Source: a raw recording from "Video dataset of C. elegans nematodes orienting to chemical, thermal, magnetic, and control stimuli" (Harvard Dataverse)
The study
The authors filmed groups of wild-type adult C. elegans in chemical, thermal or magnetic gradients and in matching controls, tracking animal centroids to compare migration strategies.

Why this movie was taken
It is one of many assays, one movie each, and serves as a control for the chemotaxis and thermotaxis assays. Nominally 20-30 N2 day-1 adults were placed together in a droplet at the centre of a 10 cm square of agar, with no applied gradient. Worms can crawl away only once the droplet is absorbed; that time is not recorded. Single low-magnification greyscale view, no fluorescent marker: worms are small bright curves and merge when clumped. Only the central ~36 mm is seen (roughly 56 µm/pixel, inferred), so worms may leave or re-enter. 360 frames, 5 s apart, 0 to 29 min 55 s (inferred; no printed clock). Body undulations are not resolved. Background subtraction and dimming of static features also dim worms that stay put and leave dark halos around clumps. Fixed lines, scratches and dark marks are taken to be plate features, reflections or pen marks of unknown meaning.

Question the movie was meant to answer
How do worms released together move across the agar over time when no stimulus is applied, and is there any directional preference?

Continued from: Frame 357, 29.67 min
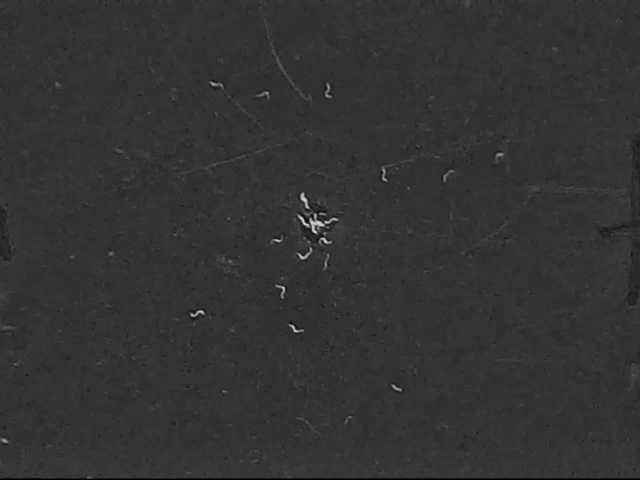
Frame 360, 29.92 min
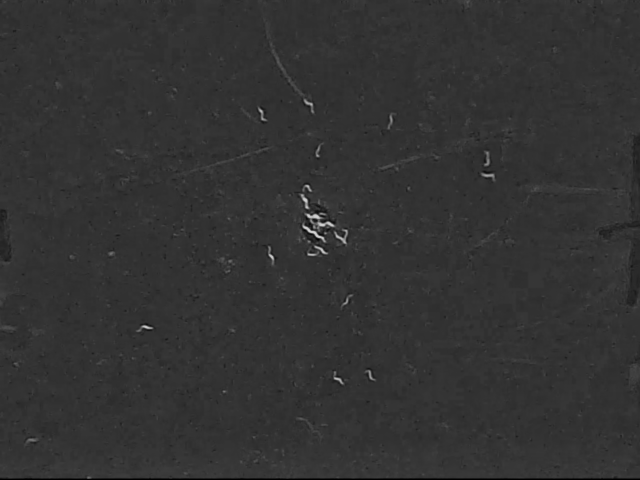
The group ends the recording spread out but still turning over around its release point, as worms on long runs independently reorient. About nine stay beyond 6 mm: two distant animals come within that range as another leaves it. Most distant worms move inward at roughly 0.15–0.25 mm/s from different bearings, while at least two run outward. Independent turns could produce this, though release-site cues remain possible. The worm at the far corner pauses at the field edge near 29.75 min and then comes back inward along much the same line, as a reversal would produce. Another worm, about 4 mm out, hooks and then heads inward, consistent with a reversal or turn.

Two worms touch about 10 mm out at 29.84 min and separate within 5 s. At the release point, one thick body resolves into a hooked worm and a slim one as other bodies spread over nearly 4 mm. Film adhesion is probably weaker, yet about half the visible worms remain there. This movie supports delayed, incomplete dispersal with no evident preferred heading; one group cannot exclude a weak bias.

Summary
Each worm crawls by alternating dorsal and ventral muscle bends, while its nervous system intersperses runs with reversals and turns. Dispersal also requires release from liquid and neighbours. At 0.00 min the worms form one tangle about 2 mm across, probably held by the droplet's surface tension. The first separates by 2.08 min and three are clear at 3.75 min, but most soon rejoin. One explorer makes repeated loops out to about 11 mm at roughly 0.07–0.09 mm/s and rejoins by 14.92 min.

The tangle loosens into bundles and single bodies by 15.92 min, probably as films drain. Sustained escape begins near 18 min, with runs of about 0.2–0.28 mm/s. About seven worms are clear at 22.84 min and ten at 24.00 min. Many arc, double back or return, and the local group repeatedly spreads and contracts, as around 26.92 min. Worms beyond 6 mm rise from about four at 28.25 min to about nine at 29.67 and 29.92 min, while about half of those visible remain near the release point.

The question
The movie answers this partly. Without a stimulus, these worms disperse late, gradually and incompletely: confined at 0.00 min, still clustered at 15.92 min, and spread over most bearings at 26.92 and 29.92 min. The delay probably belongs to this droplet more than to the worms' own programme, since on one other control plate several worms are already far out at the start, while on another most are still clumped past 18 min. Individual paths mix long curved runs with reorientation and returns. No shared heading is evident. Exits that favoured one side at 19.84 min were offset by opposite exits by 21.42 min, and the one-sidedness at 24.92 min had gone by 25.42 min. By 29.92 min the bearings of worms more than 3 mm out nearly cancel. A weak bias cannot be excluded: this is one group, worms merge or leave the field, some identities are uncertain, and free movement fills only the last 12 minutes. Tracked headings pooled across controls are needed.

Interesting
1. Later runners move about three times faster than the early explorer. Better grip on drying agar, a change in behavioural state or individual variation could explain this. The difference is clear, but it rests on one early worm and its cause is unknown. Vary agar dryness and time off food separately, and track individuals at higher magnification.

2. Worms often return to the release point or circle it, even from beyond the reach of capillary films. This could reflect residual cues or simply curved runs with random turns; confidence in attraction is low. Compare returns with simulated paths, place blank and worm-conditioned droplets away from the release site, and test chemosensory mutants.

3. Bodies at the release point repeatedly bundle and separate, while chance meetings on open agar mostly end within seconds. Yet two pairs, one near 27.50 min and one near 29.00 min, leave the group in contact and crawl slowly together for about half a minute or more before parting. Local liquid carried from the release point probably prolongs contact (moderate confidence), although crowding could contribute. Release worms singly, vary droplet volume, and compare N2 with *npr-1* mutants to test social aggregation.

